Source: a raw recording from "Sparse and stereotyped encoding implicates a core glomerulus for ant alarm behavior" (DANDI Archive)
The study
The authors image odour-evoked calcium signals in the antennal lobe, the brain's first smell centre, of living clonal raider ants (Ooceraea biroi), and ask how alarm pheromones are represented across glomeruli and how alike this is between individuals.

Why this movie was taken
It is one of many recordings, each with one odour (alarm pheromone, general odorant or paraffin oil control), made to compare odours and ants. Here a 55-day-old worker receives the general odorant 3-hexanone (48%) from 2.3 to 7.3 s. Olfactory sensory neurons express GCaMP6s (ObirOrco-QF2, 15xQUAS-GCaMP6s); their axons end in glomeruli, which brighten as calcium rises. Two-photon imaging, right antennal lobe; up is lateral, right anterior, though the picture may be rotated or mirrored. Left panel: fluorescence, dim planes brightened. Right panel: largest dF/F among the planes against the first two volumes, black 0% or less to white +204%; falls are not shown, and movement or depth drift can cause speckle, patches or bright edges. Maximum projection of 8 of 33 planes (35-140 µm deep), so depths overlap; sideways movement corrected, bleaching not. 40 volumes, about 1.2 s apart, 0 to 47.18 s; 0.385 µm per pixel.

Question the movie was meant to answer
Does fluorescence in the antennal lobe change around the 3-hexanone stimulus, and if so where, when and for how long?

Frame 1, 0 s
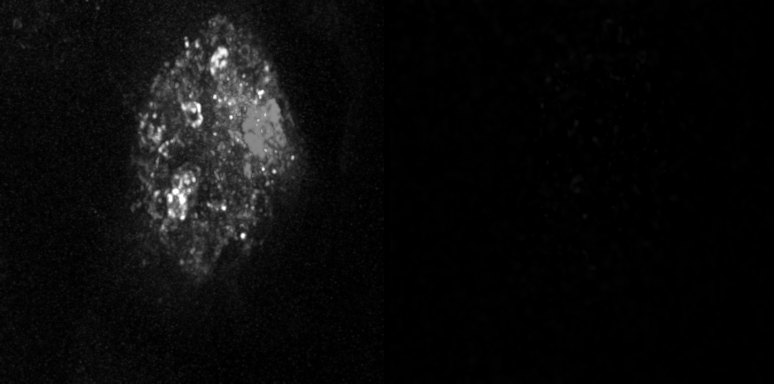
The antennal lobe is at rest, before any odour reaches the ant. Olfactory sensory neurons in the antenna detect volatile molecules through odorant receptors that work together with the co-receptor Orco, and they send their axons into this lobe. In insects generally, neurons sharing a receptor converge on the same glomerulus, where they synapse with projection neurons and local interneurons. Clonal raider ants have about 500 glomeruli, reflecting a greatly expanded receptor family.

GCaMP6s is in the sensory neurons only, so this movie reports calcium in their axon terminals, the input to the lobe, and not the activity of their targets. The puff of 3-hexanone from 2.3 s should drive only those neurons whose receptors bind this ketone, so the test is which glomeruli light up and for how long.

For now, the terminals show uneven resting fluorescence: a few ring-like or clustered glomeruli and scattered puncta stand out from dimmer neuropil. Such differences probably mix reporter level, axon density and resting calcium, so brightness alone does not mean activity. The flat patch at the presumed anterior edge looks clipped, which could hide a rise there. The dF/F map is nearly black, as expected for a volume that helps define the baseline.

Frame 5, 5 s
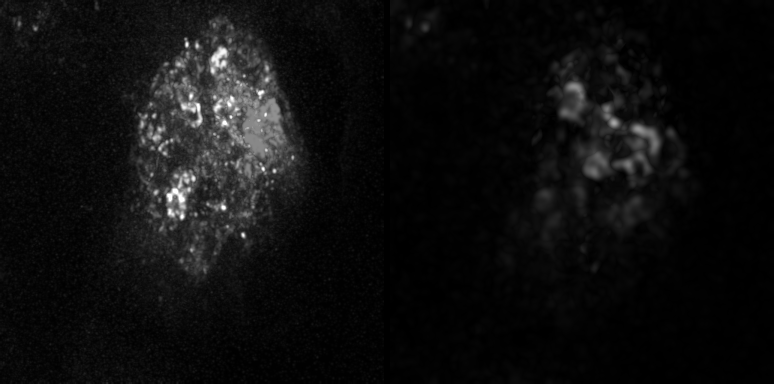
A subset of Orco-dependent sensory neurons is now responding to 3-hexanone, and calcium is rising in their terminals within selected glomeruli. The map has only faint, scattered change in the 2 s volume, around valve opening. At 4 s, a rounded glomerulus and a curved band near the presumed anterior side begin to rise, and by 5 s both are much stronger, joined by several neighbours across the mid-lobe. The lag probably combines odour delivery with GCaMP6s's slow rise.

Some responses outline a rim around a dimmer core, which fits terminals concentrated at the glomerular edge, as in other Hymenoptera. The brightest resting clusters change little, so baseline brightness is not predicting responsiveness. The curved band appears to overlap the clipped patch, so rises there are not entirely hidden, perhaps because they come from another depth.

Specks outside the lobe appear from 2 s, so some depth shift is likely, but it would not readily produce these growing, glomerulus-sized signals.

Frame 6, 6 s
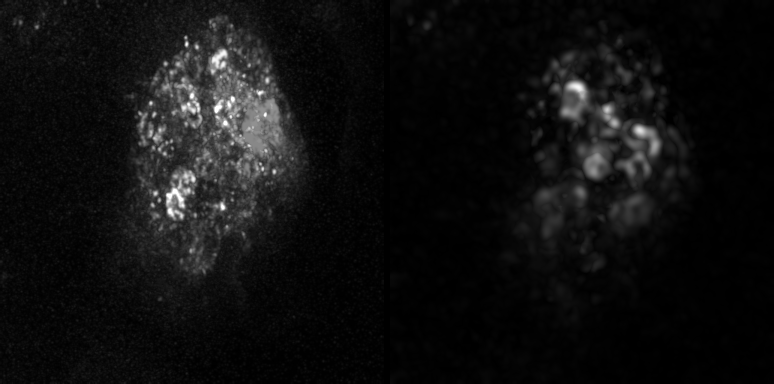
The sensory neurons are still being driven by 3-hexanone, and terminal calcium keeps climbing in every glomerulus that already responded, though at different rates. The rimmed glomerulus on the presumed posterior-lateral side gains most, its signal growing by about two-thirds in one volume; the curved anterior band and the round mid-lobe glomerulus gain about 40%, and the branched response beside the band about a quarter. No input has levelled off, so the spread probably reflects differences in receptor affinity, firing adaptation or presynaptic inhibition acting on the rise.

Weaker, broader signals toward the presumed medial side, only hinted at 5 s, are now clearer and have glomerulus-like outlines. They could be inputs with less sensitive receptors recruited by this concentrated odour, or deeper glomeruli blurred by scatter. Much of the lobe remains dark, so the response is still selective.

The resting puncta and the clipped patch change texture, and fine speckle spreads along the lateral edge, so a small depth shift probably contributes there. The main responders keep their places and shapes as they strengthen, which favours real calcium entry.

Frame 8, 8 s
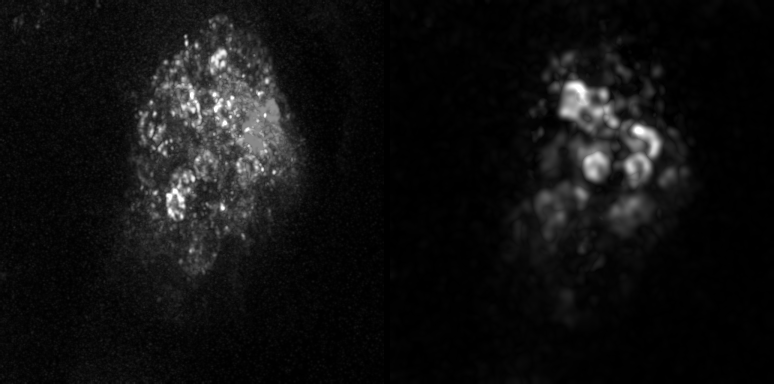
Calcium in the 3-hexanone-responsive terminals is still high, and still climbing in every responding glomerulus, about a second after the valve should have closed at 7.3 s. The branched response beside the curved band gains most among the established inputs, by about 80% since 6 s, and has filled out into a nearly complete ring; the round mid-lobe glomerulus gains over half. Both now show as rings in the raw fluorescence too, so their rise is not just a product of the dF/F calculation.

The posterior-lateral glomerulus brightens across its core, and a small ring emerges beside it, faint at 7 s and clear by 8 s. This could be a later-recruited input or one moved into view by depth drift. The broader medial responses stay weak but also grow by about half, keeping pace with the band, so they behave like part of the same odour response.

Lingering odour, continued firing and slow GCaMP6s kinetics could each explain the overshoot. Specks outside the lobe fade as these glomeruli strengthen, while fine speckle within the lobe persists. The steady growth of fixed, glomerulus-shaped signals is the better evidence for calcium.

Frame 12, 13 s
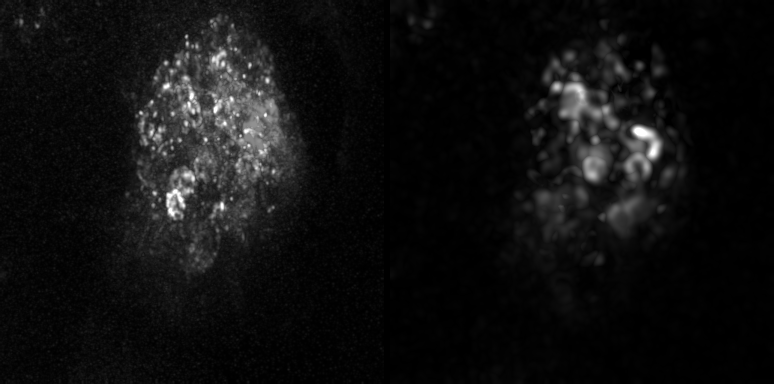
The 3-hexanone response has passed its peak in most glomeruli, and terminal calcium is falling, although it remains well above baseline about 6 s after valve closure. The posterior-lateral glomerulus, its small neighbouring ring and the round mid-lobe glomerulus fade progressively from about 10 s and have lost about a quarter of their signal, as has the broad medial response on the posterior side; the anterior medial one declines less. Fewer odour molecules on the receptors, calcium clearance from the terminals and slow GCaMP6s unbinding probably set this gradual decline together.

The curved band differs: it brightens further until about 11 to 12 s, appears as a fine line in the raw fluorescence too, and stays strong, while the adjoining ring peaks near 10 s and weakens. Its sensory neurons may have sensitive receptors that keep responding to residual odour, or may clear calcium more slowly. Its brightest part now reaches the top of the dF/F scale, so its true peak is hidden there.

Drift weakens that reading. A lateral cluster beside a bright resting glomerulus flashes up in the 10 s volume and drops in the next, specks outside the lobe reappear from 11 s, and the flat anterior patch, which the band appears to overlap, becomes textured. A depth shift could inflate the band's persistence and exaggerate some losses elsewhere.

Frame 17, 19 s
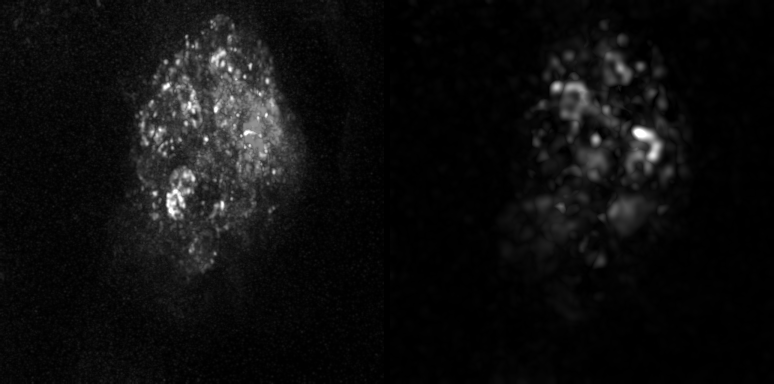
Calcium is draining from most 3-hexanone-responsive terminals, but at different rates, so about 12 s after valve closure the response has shrunk to a few persistent inputs. The round mid-lobe glomerulus loses its bright ring and becomes a dim patch with about half its 13 s signal, and the ring beside the curved band breaks into fragments. The posterior-lateral glomerulus dims more in its core than along its rim, while the broad medial responses fade but remain detectable.

The curved band is still strongest and shows no clear decline. Its brightest part sits at the top of the dF/F scale, where small losses would not show, but the fine line in the raw fluorescence is as bright as at 13 s, so a plateau is likely. GCaMP6s unbinding alone should slow all terminals similarly, so the band probably reflects sustained firing to residual odour or slower calcium clearance, unless depth drift brought brighter axons into view.

That caution applies more to a small mid-lobe spot that strengthens from about 16 s and to the lateral cluster, which flashed up once at 10 s and now returns. The cluster borders a bright resting glomerulus and both lie among shifting puncta, so late recruitment is not established.

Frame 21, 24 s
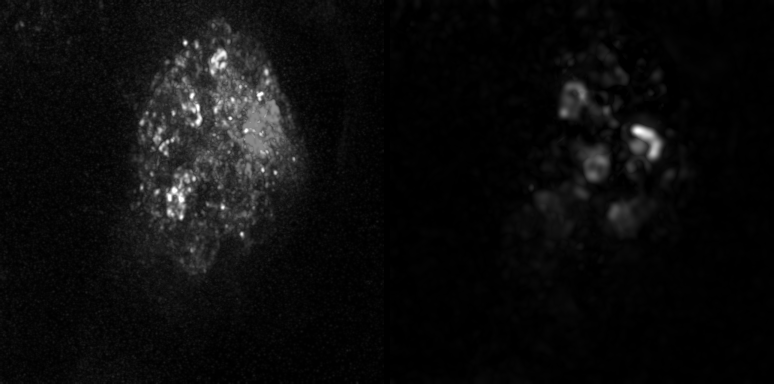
A few inputs still hold raised calcium about 17 s after the valve closed, and the sharpest change in this interval comes from the brain shifting in depth. From 19 to 23 s the curved band and the round mid-lobe glomerulus change little, while the posterior-lateral one loses about a quarter of its signal. The displacement is strongest at 22 s, when curved fragments flash up next to the brightest resting cluster. By 24 s the flat anterior patch is back and the speckle collapses within one volume, too abruptly and broadly for calcium clearance, so the tissue has probably returned close to its baseline depth, perhaps after the ant moved.

The curved band stays strongest through this return, so its persistence is not just drift and favours sustained firing or slow clearance. It does drop by over a tenth and off the top of the dF/F scale, so displacement had inflated it somewhat. The adjoining ring loses about half its signal in the same step. The posterior-lateral glomerulus keeps its rim, and the broad medial responses remain weakly detectable. The round mid-lobe glomerulus is again a compact ring, but no brighter than at 19 s, so its calcium loss was real.

The lateral cluster and small mid-lobe spot nearly vanish with the speckle, which argues against late recruitment. A round patch within the band's curve may be the inner part of the band's own glomerulus: in another 3-hexanone trial in this ant, both lie in one rounded response.

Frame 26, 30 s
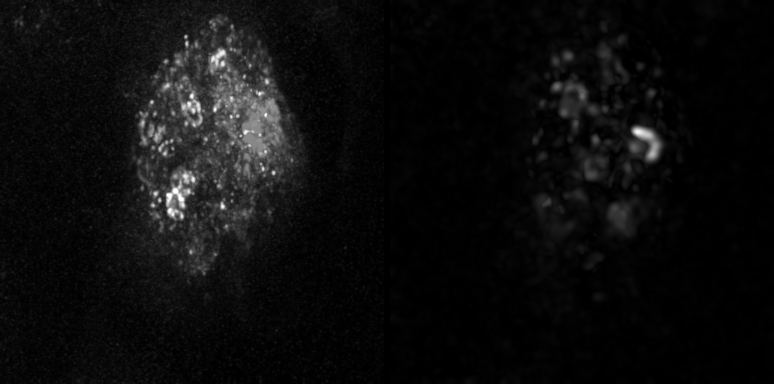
Calcium is still draining slowly from most 3-hexanone-responsive terminals, while the input forming the curved band holds on about 23 s after valve closure. The round mid-lobe glomerulus goes from a compact ring to a dim patch with some 40% less signal, and the posterior-lateral glomerulus loses rim and core signal, about a fifth in all. The broad medial responses are faint, the anterior one clearer.

The band declines only by about a tenth and keeps its shape, so its lead over the mid-lobe glomerulus widens. Bleaching, which is uncorrected, could add to the fading but would not spare one input, so sustained firing or slow calcium clearance remains likelier. The patch inside its curve also persists in place, as expected of a real residual response.

Speckle and specks outside the lobe return from 25 s, but the anterior patch stays flat, suggesting a smaller depth shift than before; displacement may therefore account for part of the mid-lobe fading. A small mid-lobe spot and one beside the posterior-lateral glomerulus reappear with it, strongest near 29 s, which further supports movement over late recruitment.

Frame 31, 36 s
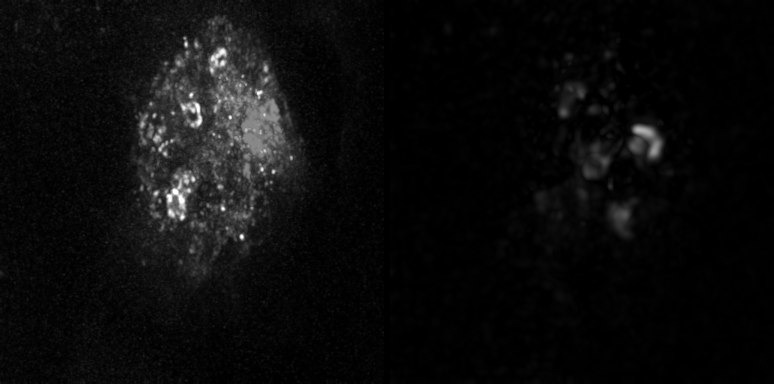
Terminal calcium is still elevated in a few 3-hexanone-responsive inputs about 29 s after valve closure, and the sharpest change here comes from the brain moving back toward its baseline depth. Between 31 and 33 s the speckle and most lateral spots collapse together, while the round mid-lobe glomerulus regains its ring and the patch inside the curved band brightens. No new odour was given, so renewed sensory input is unlikely; the same terminals are probably being sampled in register again. Some of the mid-lobe fading up to 30 s was therefore displacement.

From 33 to 36 s, a steadier stretch, the ring and the patch inside the band dim, as true calcium decline or bleaching would produce. The posterior-lateral glomerulus is down to a weak partial rim, and the posterior medial response is barely visible.

The curved band remains strongest. It loses nearly a fifth by 33 s, much of it alongside the speckle's collapse, and then holds level to 36 s while the mid-lobe ring falls. Drift had therefore probably been adding to its brightness, and the steady level left in register is the better evidence for prolonged firing or slow clearance.

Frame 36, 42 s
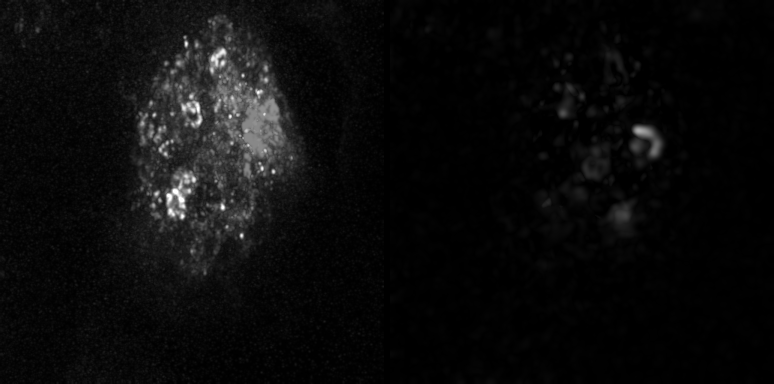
The curved band's sensory terminals still hold raised calcium about 35 s after valve closure, although they lose about a fifth of their signal over this interval, while the weaker 3-hexanone inputs sink toward baseline. In other neurons GCaMP6s decays within seconds, and in fly sensory axons most odour responses return to baseline within a 20 s recording (PMC5960692), so indicator kinetics alone are unlikely to explain this tail. Residual odour may still drive the most sensitive receptors after it has dropped below what the other inputs can detect, or calcium may clear unusually slowly here; this movie cannot separate the two.

The round mid-lobe glomerulus fades by about a third to a faint ring, and the posterior-lateral glomerulus keeps a partial rim until about 41 s, then weakens. The anterior medial response fluctuates without a clear trend after 38 s, and the patch inside the band persists but dims.

From 39 s, specks outside the lobe return, and lateral speckle and a thin lateral streak emerge with them. Another small depth shift is likelier than late recruitment, and it makes the weak inputs' exact decline uncertain.

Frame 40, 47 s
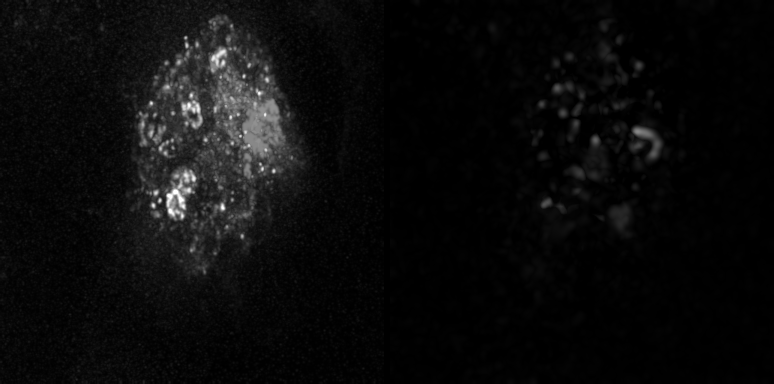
The recording ends with calcium still raised in the curved band's terminals, about 40 s after the valve closed, so this input outlasts the 5 s odour pulse many times over and its full duration is unknown. The band dims by about a quarter from 42 s but keeps its shape, which fits a slow decay of firing to residual 3-hexanone or slow calcium clearance.

The weaker inputs change mainly through movement. Speckle builds to 45 s, drops at 46 s and returns at 47 s about as strongly, now brightest in separate mid-lobe and posterior spots. Each time it rises, the patch inside the band breaks up and the mid-lobe ring blurs; at 46 s the patch regains its form and the ring returns in part. Terminals would hardly switch so fast together, so the lateral spots and the bright spot at the mid-lobe glomerulus are probably displaced resting puncta. The 46 s volume shows that weak calcium elevation probably remains in the ring, the patch and the anterior medial response, while the posterior-lateral glomerulus can no longer be separated from speckle.

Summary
Olfactory sensory neurons carry odour information from the antenna to glomeruli, and GCaMP6s in their axons reports calcium in the lobe's input terminals. Before the odour, resting fluorescence was uneven and the dF/F map nearly black. From about 4 s, after 3-hexanone onset at 2.3 s, calcium rose in a curved anterior band and the posterior-lateral glomerulus. By 5 to 6 s several mid-lobe glomeruli and weaker, broader medial areas had joined, while much of the lobe stayed dark.

Most inputs were strongest around 8 to 10 s, just after the valve closed at 7.3 s, and were falling by 13 s. The band rose until about 11 to 12 s, stayed near that level to about 21 s with its brightest part at the top of the dF/F scale, then declined slowly and was still raised at 47 s. Lingering odour, continued firing or slow calcium clearance could sustain it. Repeated depth shifts, growing from about 6 s and strongest around 13 to 22 s, altered weaker signals and inflated the band somewhat; returns near 24, 33 and 46 s exposed residual responses.

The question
Yes: fluorescence rises after 3-hexanone onset in a subset of glomeruli, notably the curved anterior band, the adjoining ring, the round mid-lobe glomerulus and the posterior-lateral glomerulus, with weaker medial responses. The movie answers where and when clearly at the level of visible regions: near-black at 0 s, rising at 4 to 6 s, strong at 8 s. It answers duration only partly. Most responses fade over tens of seconds, but the band outlasts the recording, and depth shifts and uncorrected bleaching blur the weaker decays (compare 19, 36 and 47 s). A second 3-hexanone trial in this ant shows the same main responders. With ethanol, the ring beside the band responds while the band hardly does, so the band's response is not a general effect of the air puff. Overlapping depths prevent a glomerulus count, and no paraffin oil trial was compared.

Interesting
1. The curved band's input outlasts its neighbours by tens of seconds, and does so again in the second trial. It may carry a sensitive receptor still detecting residual odour, or clear calcium slowly. I am confident of the persistence, not the cause. A dilution series, a photoionisation detector to track odour and recordings from the antenna would help separate these.

2. Inputs differ in timing: the ring beside the band peaks near 10 s and then weakens, while the band climbs longer and holds a plateau to about 21 s. Receptor affinity, adaptation or presynaptic inhibition could stagger them. Confidence is moderate: the band's exact peak is hidden by the display limit and overlaps drift, though it also peaks late in the second trial. Faster single-plane imaging with GABA receptor blockers would test this.

3. The brightest resting clusters barely respond. They may serve other odours, fire spontaneously or simply contain more reporter; a high baseline also reduces dF/F. The interpretation is uncertain. An odour panel, silencing the antennal nerve and a calcium-independent marker in the same axons would distinguish these.

